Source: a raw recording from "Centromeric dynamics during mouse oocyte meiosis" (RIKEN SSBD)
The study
Confocal time-lapses of live mouse oocytes in meiosis, following SUMO, PIAS ligases (which help attach SUMO to proteins), Sgo2 and PP2A at centromeres, and centromeric cohesion.

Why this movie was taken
It is one of several recordings of oocytes expressing mEGFP-tagged PIAS4 or PIAS1, apparently made to follow where each ligase is over time. This file was not chosen for what it shows. Left: fluorescence, mEGFP-PIAS4 in green; magenta is not named for this set and is probably H2B-mCherry (chromosomes). Right: transmitted light, middle plane only. No treatment is stated; mouse strain and stage at the first frame are not recorded. 220 frames, about 3.03 min apart, 0 to 663.3 min; time zero is simply the first frame. Each panel is 43 µm wide, 0.166 µm per pixel. Fluorescence is a maximum projection of 17 planes 1.5 µm apart, so depth is lost. Images are smoothed, gamma 0.8, with one fixed contrast per channel for this movie; a weak channel can show mostly background. Bleaching is uncorrected, so fading need not mean protein loss. Jumps of the whole field are probably re-centring of the microscope on the chromosomes.
Question the movie was meant to answer (inferred): where is PIAS4 in the oocyte, and does its distribution relative to the chromosomes change during the recording?

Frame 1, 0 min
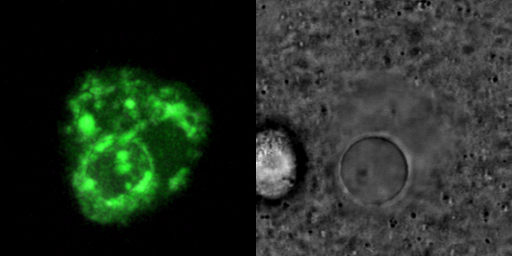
This is a mouse oocyte arrested in prophase of meiosis I, its nucleus (the germinal vesicle) still intact. The nucleus holds paired homologous chromosomes, joined by crossovers and by cohesin, and one large, compact nucleolus. When the arrest is released, Cdk1 activation normally condenses the chromosomes, breaks down the envelope and builds a spindle. Separase then cleaves arm cohesin at anaphase I, while Sgo2-PP2A protects centromeric cohesin so that sister chromatids stay together. PIAS4 helps attach SUMO to proteins, and the recording asks where it sits as the chromosomes go through such changes.

At present mEGFP-PIAS4 is almost entirely nuclear: it fills a domain about 25 µm across with no measurable signal in the granular cytoplasm, matching the smooth, organelle-free area in transmitted light. Within it, PIAS4 is concentrated in strands and clumps and in a rim around the roughly 11 µm nucleolus, leaving other nucleoplasm much dimmer. The probable H2B signal is weaker and hidden beneath it in the overlay, but has nearly the same pattern (correlation about 0.9 across the nucleus), so PIAS4 is probably bound to decondensed chromatin. The brightest clumps are probably pericentromeric heterochromatin, which gathers at the oocyte nucleolus and where SUMO has also been found in mouse oocytes (PMC9194678). Spots seemingly inside the nucleolus may lie on its surface above or below, since depth is projected.

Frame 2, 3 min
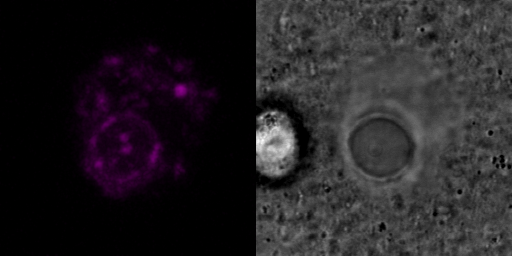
The oocyte remains in prophase I. The germinal vesicle still excludes organelles and keeps its compact nucleolus, so there is no sign of envelope breakdown. What is new is an unobstructed view of the chromatin, probably through H2B-mCherry. It rings the nucleolus and forms clumps on it and out in the nucleoplasm, as expected of decondensed chromosomes with clustered heterochromatin.

Allowing for a shift of the whole field, the nucleolar rim, its thickened arcs and the paired spots over the nucleolus match the earlier PIAS4 pattern, which strengthens the case for PIAS4 on chromatin. The largest PIAS4 body also has a chromatin counterpart about as strong as most other clumps, so it need not be a body poor in DNA. One clump far from the nucleolus is distinctly brighter in chromatin than at 0 min, perhaps because several strands now overlap in projection.

mEGFP-PIAS4 is absent here, even as background noise, while the chromatin signal is as strong as at 0 min. Such a total blank in a single frame means that the PIAS4 channel was not recorded, not that PIAS4 was lost.

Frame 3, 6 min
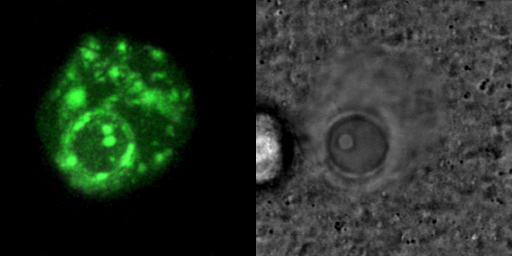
The oocyte stays in prophase I arrest with an intact germinal vesicle. mEGFP-PIAS4 is again concentrated about 26 µm across, in the same nucleolar rim, paired spots, large body and nucleoplasmic strands, so its absence at 3 min was a recording gap, not loss of protein. The probable H2B signal lies beneath it at unchanged strength and follows the same structures (correlation about 0.9 across the nucleus).

PIAS4 again marks the rim, arcs and paired spots seen in chromatin at 3 min, supporting its association with perinucleolar heterochromatin. Every strong chromatin clump now coincides with strong PIAS4, although the two vary somewhat in proportion: the largest PIAS4 body is only moderately rich in chromatin, while the paired spots are rich in both. The brightest PIAS4 bodies are near saturation, so their true ratio to DNA cannot be read.

Relative to the nucleolar outline, the paired spots have moved 1.5 to 2 µm off centre, and a pale vacuole-like inclusion has shifted roughly the opposite way. The nucleolus may be rolling with its attached chromatin, though a focus change could move the inclusion.

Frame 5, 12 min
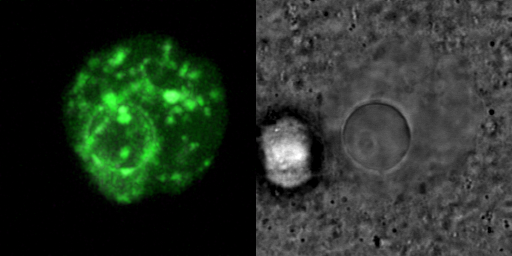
The germinal vesicle is intact and still retains mEGFP-PIAS4, so prophase I continues, but its contents are moving. The nucleolus appears to be rolling together with its attached chromatin. Relative to the nucleolar rim, the paired PIAS4 spots travel steadily, about 2.5 µm in 6 min, and now sit near its edge. A lower spot moves the same way, while an arc on the rim slips inward in the opposite direction, as expected for the near and far faces of a turning sphere. This strengthens the earlier suggestion of rolling, since the projected spots, unlike the pale inclusion, do not depend on one focal plane.

The nuclear outline now has shallow dents. Forces from cytoplasmic actin and microtubules are known to shake the oocyte nucleus and stir its contents, and probably act here. The dents are not evidence of breakdown, as PIAS4 has not leaked out.

Away from the nucleolus, one PIAS4 clump has become brighter and more compact, with a pale core suggesting overlapping chromatin. Reorientation of the clump could look the same as true condensation.

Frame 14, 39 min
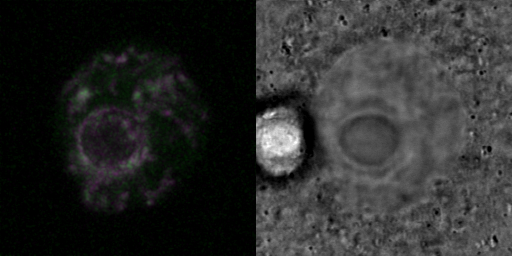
The oocyte is leaving prophase arrest: mEGFP-PIAS4 drains from the germinal vesicle, as expected when Cdk1 activity makes the nuclear envelope permeable. Up to 30 min PIAS4 stayed bright and nuclear, while its spots kept shifting around the nucleolus. It begins to fall at 33 min, dims across nucleoplasm and chromatin alike by 36 min, and at 39 min only a small part remains, longest in a large clump near the nucleolus.

The protein is going into the cytoplasm. Cytoplasmic signal was absent until 30 min, then appears at 33 to 36 min and rises through 39 min, exactly as the nucleus empties. Spread through a far larger volume it stays faint, so dilution could explain most of the loss, though some degradation is not excluded. Because chromatin loses PIAS4 too, its binding is probably exchangeable or actively released at meiotic entry; what remains at 39 min still follows the chromatin.

Bleaching would not be so abrupt or fill the cytoplasm, and the stepwise fall differs from the one-frame gap at 3 min.

The probable H2B signal persists around the nucleolus and in strands, visible now that PIAS4 no longer masks it. The nucleolus and organelle-free zone remain, so disassembly is at an early stage, before obvious chromosome condensation.

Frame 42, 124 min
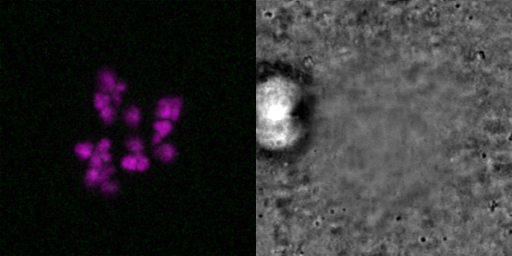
The oocyte has resumed meiosis: the germinal vesicle has broken down and its chromosomes have condensed, taking it into prometaphase I. The fast phase came first. By 45 min the nucleolus was gone and its chromatin had collapsed into a clump; by 55 min the nuclear outline had vanished too and chromatin had drawn in from about 25 to 18 µm across as bright strands. By 67 to 82 min these had shortened into thick bodies, many packed in one clump. That clump then loosened, and now short, lobed bodies, probably bivalents, lie in several groups. They span about 18 by 21 µm, so they are separating from one another without yet forming a plate.

An organelle-poor zone persists without a sharp edge. Microtubules, unseen here, are probably assembling there and pushing the bivalents apart, as known in mouse oocytes.

Nearly all mEGFP-PIAS4 has left the chromatin, but a small pool stays on the condensing chromosomes, hidden beneath the H2B signal. It is only a few per cent of the prophase level, yet three to four times the surrounding cytoplasm at 58 to 88 min, falling to about twice by 124 min. It follows whole bivalents, with no centromere dots resolved. So most PIAS4 is released at breakdown, while a retained fraction is lost slowly.

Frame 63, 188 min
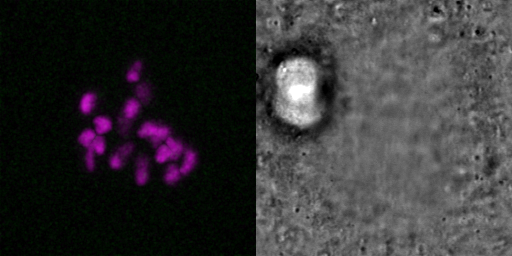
The oocyte remains in prometaphase I, with its chromosomes being moved individually rather than gathered into a plate. The loose groups seen at 124 min break up and regroup. Between 145 and 157 min they still surround a chromatin-poor centre; by 167 min they occupy only about 16 µm along one axis, then spread again to about 20 by 21 µm at 188 min. The overall spread has therefore hardly grown since 124 min, so my earlier picture of bivalents being pushed apart fits less well now than repeated repositioning.

Several bivalents look longer and narrower from 176 min onward, probably because microtubules have begun pulling homologous kinetochores apart while crossovers and arm cohesin hold them together. Rotation into side view could give the same shape. In mouse oocytes such attachments are known to form and be corrected repeatedly before stable biorientation. The smooth, organelle-poor zone persists and could house the spindle, but no fibres or poles are resolved.

The residual mEGFP-PIAS4 on the bivalents keeps fading, from about 2.2 to 1.7 times the surrounding cytoplasm, although the H2B signal does not. PIAS4 is therefore still dissociating slowly rather than being stably held.

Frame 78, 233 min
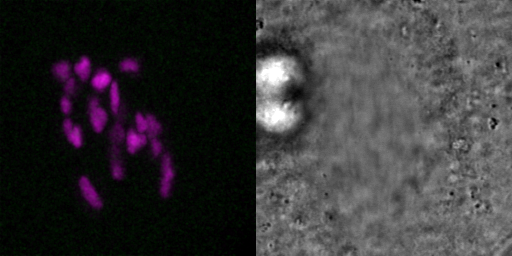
The oocyte is still in prometaphase I, but its bivalents are now probably held in a bipolar spindle. The chromosome set lengthens along one axis from about 21 µm at 188 min to 28 or 29 µm at 212 to 218 min, then shortens to about 26 µm, while its width stays near 20 µm. From 212 min, more bivalents become long and narrow roughly parallel to that axis, some reaching 7 µm. An outlying bivalent stays short until 224 min, then is elongated by 233 min.

This shared direction makes chance rotation a weaker explanation and favours homologous kinetochores being pulled toward opposite poles while crossovers and arm cohesin resist. Faint streaks running the same way through the organelle-poor zone may be spindle fibres. Several bivalents near one end remain compact, either without tension or seen end-on, and no plate has formed, so congression is incomplete.

mEGFP-PIAS4 on the bivalents is close to its lowest, only about 1.3 to 1.7 times the surrounding cytoplasm, with no clear gain on strongly stretched bivalents; stretching by the spindle does not visibly recruit it.

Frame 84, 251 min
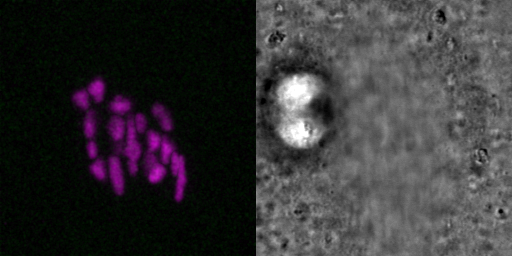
The oocyte is congressing its bivalents: outliers are being brought toward the middle of the probable spindle, while the set shortens along its axis from about 26 to 21 µm and stays 19 to 20 µm wide. The clearest case is the elongated outlier at one end. It lies about 10 µm from its nearest axial neighbour, centre to centre, at 233 min and within about 4 µm by 245 min, moving fastest between 236 and 242 min at roughly 0.6 µm/min, then slows and stays alongside. It remains stretched throughout, so it probably moved under opposing kinetochore pulls, perhaps with chromosome-arm motors helping.

At the other end, a compact bivalent bends into a hook at 239 min, then lengthens and moves about 5 µm inward relative to the still-compact pair beyond it. This suggests that at least one of the compact bivalents lacked tension and gained it, though turning could contribute.

The bivalents now form an oblique band rather than a tight plate, with no homologue separation. mEGFP-PIAS4 on them remains faint, about 1.7 times the surrounding cytoplasm, so congression happens with little PIAS4 on the chromosomes.

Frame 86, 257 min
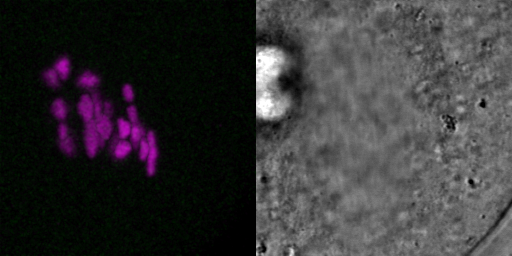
The oocyte continues to adjust its bivalents within the probable metaphase I spindle, but congression has slowed. The set stays about 20 by 20 µm as an oblique band. On one side a long bivalent moves roughly 2 µm inward relative to its neighbours and merges, in projection, with the central group. On the other side an elongated bivalent seems to stretch from about 5 to 6.5 µm with a narrow middle, probably homologues pulled apart but still linked; overlap with a neighbour could mimic this. The compact pair at the far end has barely moved inward, so anaphase has not begun.

Chromosomes, inclusion and granules shift together by about 7 µm, so the oocyte or stage drifted; this is not evidence of spindle migration.

The drift brings the oocyte's edge into view. The PIAS4 channel is darker outside it, so the cytoplasm holds a faint signal. Cytoplasm showed none before the nucleus emptied, so this is mainly dispersed mEGFP-PIAS4 rather than autofluorescence. The bivalents stand out only about 1.6 times above it.

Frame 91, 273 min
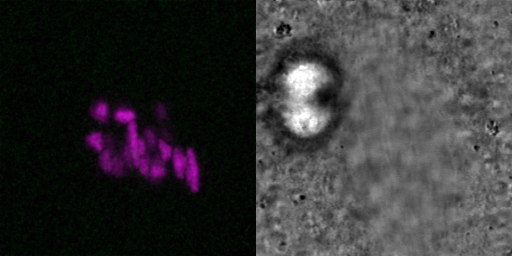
The oocyte resumes congression, pulling in the lagging end of its chromosome set. The set shortens along the probable spindle axis from about 20 to 16 µm, mostly by 264 min, while its width stays near 19 µm. Tilting could foreshorten it, but the outermost side bivalent stays 7 to 8 µm long, favouring real inward movement.

The compact pair that had stalled at the far end now moves inward with it. From 267 min its dimmer member appears to run ahead toward the band, widening the gap within the pair from 2 or 3 µm to about 5 µm. These are probably two bivalents gaining attachments at different times; homologues of one bivalent are less likely but cannot be excluded.

Another outlying bivalent fades almost in place, probably by leaving the imaged depth, so not every chromosome may now be captured. There is no coordinated homologue separation, and mEGFP-PIAS4 on the chromosomes stays at the same low level, about 1.7 times the surrounding cytoplasm.

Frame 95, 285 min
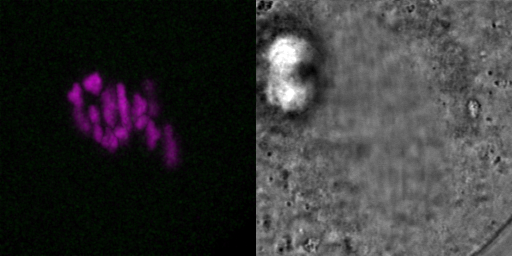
The oocyte keeps its chromosomes in the oblique band and spends this interval ordering them along the probable spindle axis rather than compacting them further. The set stays about 19 by 16 µm, so the shortening seen up to 273 min has stopped. Within it, several rounded or merged bivalents on the less ordered side become separate, narrower bodies lying roughly parallel, most clearly from 282 min. This is what progressive biorientation would produce, with homologous kinetochores under opposing pull while crossovers and arm cohesin hold. Faint streaks running the same way in the smooth zone fit spindle fibres.

One of the two rounded bivalents at the lagging end becomes wedge-shaped and extends toward the band, perhaps gaining tension; the other stays compact. Their dimming at 276 to 279 min and recovery by 282 min is probably a change in depth, not in chromatin. The long side bivalent, still about 7.5 µm, likewise dims by 285 min.

No coordinated homologue separation is seen. mEGFP-PIAS4 on the chromosomes is unchanged and faint, about 1.6 times the surrounding cytoplasm. The common 5 µm shift is again drift.

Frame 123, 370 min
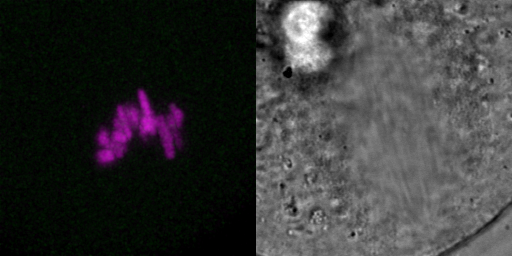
The oocyte is forming a metaphase-like chromosome band and has probably begun moving its spindle toward the cortex. Relative to the inclusion, the chromosome set advances about 7 µm, fairly gradually (about 0.08 µm/min), and its centre ends roughly 5 µm nearer the cell edge. The inclusion stays about 43 µm from that edge, so, unlike the common drift seen earlier, this is movement within the cell. In mouse oocytes, slow migration along the spindle axis is driven by cytoplasmic actin.

The band narrows from about 19 to 15 µm across, and its lagging end moves poleward past the middle bivalents, turning the oblique band into an arch by 342 min. The central bivalents are long and parallel to fibres now clearer in the organelle-poor zone, strengthening the case for biorientation. Two bodies project poleward at 354 min, but at least one rejoins the band by 370 min, so this is not anaphase. A compact pair persists at one end.

mEGFP-PIAS4 has stopped declining. Its signal on the chromosomes is now slightly higher, about 1.8 times a cytoplasm that is itself brightening, which bleaching cannot explain; newly made fusion protein is a likely source.

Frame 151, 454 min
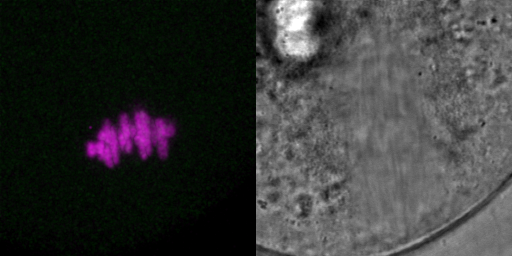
The oocyte completes most of its congression, turning the arch of bivalents into a metaphase I plate. The set shortens along the spindle axis from about 13 to 10 µm, chiefly between 385 and 412 min. The compact pair joins the band in that period, as does a short body lying on its cortical side at 397 min. This fits late bivalents gaining balanced kinetochore pulls; the plate now consists mainly of elongated, parallel bivalents.

The plate then tilts by 427 to 439 min and partly levels by 454 min. The fibres, visible on both sides of the chromosomes, turn with it, so the whole spindle is probably rocking rather than individual bivalents slipping.

Migration continues: the plate gains roughly 3 to 4 µm on the inclusion and lies 17 to 19 µm from the cell edge, while the fibre zone's leading end comes much closer to it. Homologues remain together, so separase has probably not yet cleaved arm cohesin.

mEGFP-PIAS4 is increasing on the aligned chromosomes faster than around them, from about 1.8 to 2.2 times the surrounding cytoplasm by 454 min. Denser packing of the plate may add to this, but the signal is clearly present before anaphase.

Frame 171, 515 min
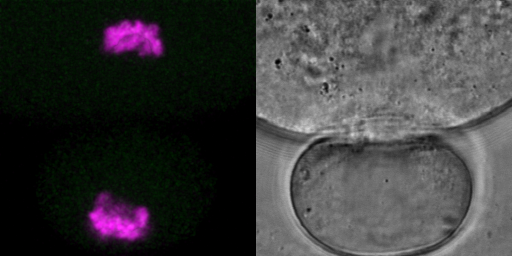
The oocyte completes anaphase I and extrudes its first polar body, so it is now passing toward meiosis II. At 463 min the metaphase plate is intact, with spindle fibres reaching close to the cortex. At 467 min the homologues are just parting, and the two sets are about 13 µm apart at 470 min and 21 µm at 476 min. Separase was therefore probably activated shortly before 467 min, cleaving arm cohesin and releasing homologues. Sister chromatids are not resolved here, though Sgo2-PP2A normally keeps them joined.

The sets reach about 28 µm apart by 485 min, then stay near 30 µm, so segregation is fast and brief. The cortex bulges at 473 min, before the outer set arrives; at 476 min that set enters through a neck about 16 µm wide, and by 485 min there is a rounded polar body with a boundary across its base. Final abscission cannot be judged.

Each set then packs from distinct bodies into a brighter mass about 10 µm wide. One body that ran about 3 µm ahead of the polar-body set at 473 to 476 min has merged with it by 479 min.

mEGFP-PIAS4 fills both cells faintly and stays on both chromosome sets, about twice the surrounding cytoplasm by 515 min, so the weak chromosomal pool passes to oocyte and polar body alike. Compaction of the sets may account for part of its brightness.

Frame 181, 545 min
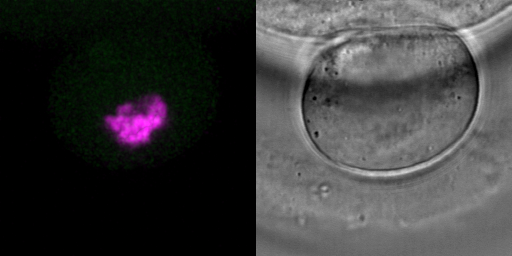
The oocyte has moved past anaphase I without rebuilding nuclei: both chromosome sets stay as compact, lobed masses about 30 µm apart while both are fully in view, so segregation is over. Mouse oocytes are known to skip interphase here, with Cdk1 activity rising again to keep the chromosomes condensed for meiosis II. That fits, but the oocyte's own set leaves the view after 536 min, so assembly of its second spindle cannot be followed. The microscope now probably tracks the polar-body chromosomes instead.

The polar body seems rounder, its visible depth growing from about 19 to 23 µm while its width stays near 30 µm. Relaxing cortical tension could do this, but the focal plane shifts from 536 min, as the oocyte's overlapping edge shows, so a different section may explain it.

The polar-body set shows separate lobes around a paler middle at 539 min, then looks denser and tilted at 545 min. This is probably the mass turning, not decondensation.

mEGFP-PIAS4 stays diffuse in the polar body and about 2.3 times brighter on its chromosomes, so PIAS4 is still held on chromosomes that will not be used.

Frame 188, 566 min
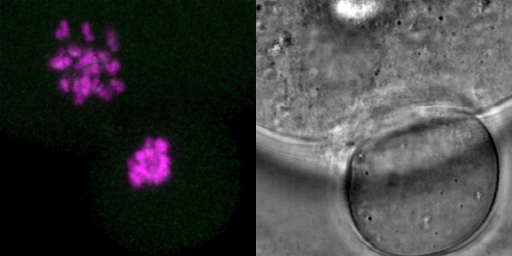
The oocyte is probably in prometaphase II, while its polar body keeps chromosomes packed together. When the oocyte's set returns to view from 557 min, the compact mass last seen at 536 min has opened into distinct condensed bodies spread over about 13 by 14 µm. These are probably dyads, sister chromatids joined by centromeric cohesin, being moved apart by a new spindle, so meiosis II can be followed after all. No nucleus re-formed.

The polar-body set narrows to a bar about 11 by 4 µm at 557 min, then broadens to a pale-centred ring by 566 min. This fits a disc turning from edge-on to face-on and supports the earlier rotation reading. The sets are now about 20 µm apart in projection, but this could be tilting. The polar body narrows from 30 to about 25 µm, favouring rounding, though focus also changes.

mEGFP-PIAS4 marks the dyads at about 1.9 times the oocyte cytoplasm and the polar-body chromosomes at about 2.5 times theirs. A separate small patch at the cell contact, free of chromatin, is visible from about 554 min and may be the midbody.

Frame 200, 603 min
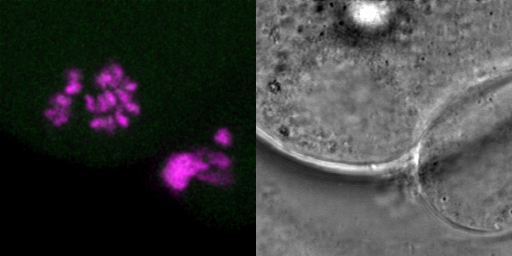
The oocyte is in prometaphase II, with its dyads being moved individually. They spread from about 13 to 18 µm along one axis by 591 min, then narrow to about 16 µm. A minority gathers into an arc on the side away from the polar body, leaving a gap. The unequal groups, and paired lobes in several bodies, argue against anaphase II. Spindle forces probably drive this within the persistent organelle-poor zone, but no plate exists.

The polar-body chromosomes lose their compact ring. From about 570 min faint chromatin reaches toward the cell contact; the mass then flares into a wedge and becomes dense beside the contact, while other chromatin trails behind and one body separates by 597 to 603 min. Rotation alone cannot explain this. Residual microtubules or cortical contraction may pull it; a transient notch in the polar-body outline from 570 to about 579 min fits contraction.

The small PIAS4 patch stays at the contact and brightens until about 582 min, so it is real and perhaps midbody-associated; the chromatin then reaches and covers it. The dyads carry mEGFP-PIAS4 at about 1.7 times the cytoplasm and the polar-body chromatin at about 2.7 times its own.

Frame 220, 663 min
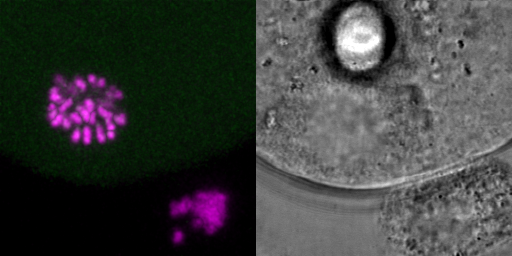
The oocyte is organising its dyads into what is probably a metaphase II plate seen nearly end-on. The separate arc closes on the main group between 612 and 624 min, narrowing the set from about 16 to 14 µm. By 642 to 654 min distinct dyads form a rosette, many pointing radially, and it remains about 13 by 12 µm at 663 min. A prometaphase ring could look the same, since depth is projected; no anaphase II is seen. The dyads carry mEGFP-PIAS4 at about 1.7 times a cytoplasm that has become brighter still, again without resolved centromere dots.

The polar body gathers its scattered chromatin, degenerates and lyses. From 642 to 654 min its chromatin packs tighter and brighter while losing its PIAS4 enrichment, and its granules withdraw from a clear rim. Between 654 and 658 min the smooth outline vanishes and the PIAS4 signal drops to background throughout, leaving ragged granular material and chromatin. Membrane rupture releases soluble protein, so the polar body's PIAS4 was soluble or loosely bound; mouse first polar bodies often degenerate. The chromatin left behind is still bright in H2B yet has no PIAS4-channel signal, which also shows that the signal on the dyads is not spill-over from H2B.

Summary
The oocyte halves its chromosome content by linking homologues, pulling them toward opposite poles and then releasing their arm cohesion, while sister centromeres normally stay joined. It began in prophase I with mEGFP-PIAS4 in the germinal vesicle, which emptied into the cytoplasm between 33 and 42 min. The nucleolus was gone by 45 min, the nuclear outline by 55 min, and the chromosomes condensed by 67 to 82 min. Bivalents were repeatedly repositioned, then stretched along a common axis from about 212 min, probably by a bipolar spindle. Congression was slow and uneven: outliers joined between 239 and 273 min, and a plate formed mainly between 385 and 412 min as the spindle apparently migrated toward the cortex. Homologues began parting at 467 min, and a polar body was evident by 485 min. The oocyte's set never rebuilt a nucleus in view. Dyads dispersed by 557 min and probably formed a metaphase II plate, seen end-on, by 654 to 663 min. The polar body lysed between 654 and 658 min.

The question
The movie answers this largely. From 0 to 30 min PIAS4 is nuclear and follows chromatin closely (correlation about 0.9), including the nucleolar rim. It then falls sharply in the nucleus as a faint cytoplasmic signal appears, too abruptly for bleaching. A few per cent stays on the condensing chromosomes, hidden in the overlay by the chromosome signal: three to four times the surroundings at 58 to 88 min, fading to about 1.6 times by 260 to 285 min. It then grows again, to about twice on the metaphase I plate and both anaphase sets, and about 1.7 times on dyads at 663 min against a brighter cytoplasm. Two other PIAS4 oocytes show the same fall and later rise. Spill-over from H2B is unlikely: a PIAS1 oocyte shows no consistent chromosomal excess, and the lysed polar body's bright chromatin has no PIAS4 signal. No centromere dots are resolved, so a specifically centromeric pool is neither shown nor excluded. The chromosome marker's identity as H2B is inferred. Dilution explains much of the early loss; degradation cannot be excluded.

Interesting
1. A small chromosomal pool of PIAS4 outlasts nuclear breakdown and decays over about three hours, much more slowly than the bulk, which leaves within about ten minutes. PIAS4 may have a tightly bound fraction, perhaps at SUMO-modified chromatin proteins. Confidence in the pool is high, in its function low, and overexpression could contribute. Photobleaching recovery, endogenous staining with a centromere marker, and a SUMO-binding mutant would test this.

2. PIAS4 rises steadily in the cytoplasm from metaphase I to metaphase II despite bleaching, and on chromosomes with it. The fusion is probably being newly made from injected mRNA. Confidence is moderate, since depth and contrast could contribute; a sister oocyte that extruded no polar body by the end shows the rise too, so it does not depend on anaphase. Summed intensities and blocking translation would help.

3. Polar-body chromatin lost its compact ring from about 570 min, reached toward the oocyte contact and scattered, then regathered and lost its PIAS4 just before lysis. Residual microtubules or cortical contraction may pull it, or it may be an early sign of degeneration. The movement is fairly certain, its cause is not. Imaging tubulin, actin and a membrane-integrity dye, with nocodazole after extrusion, would distinguish these.

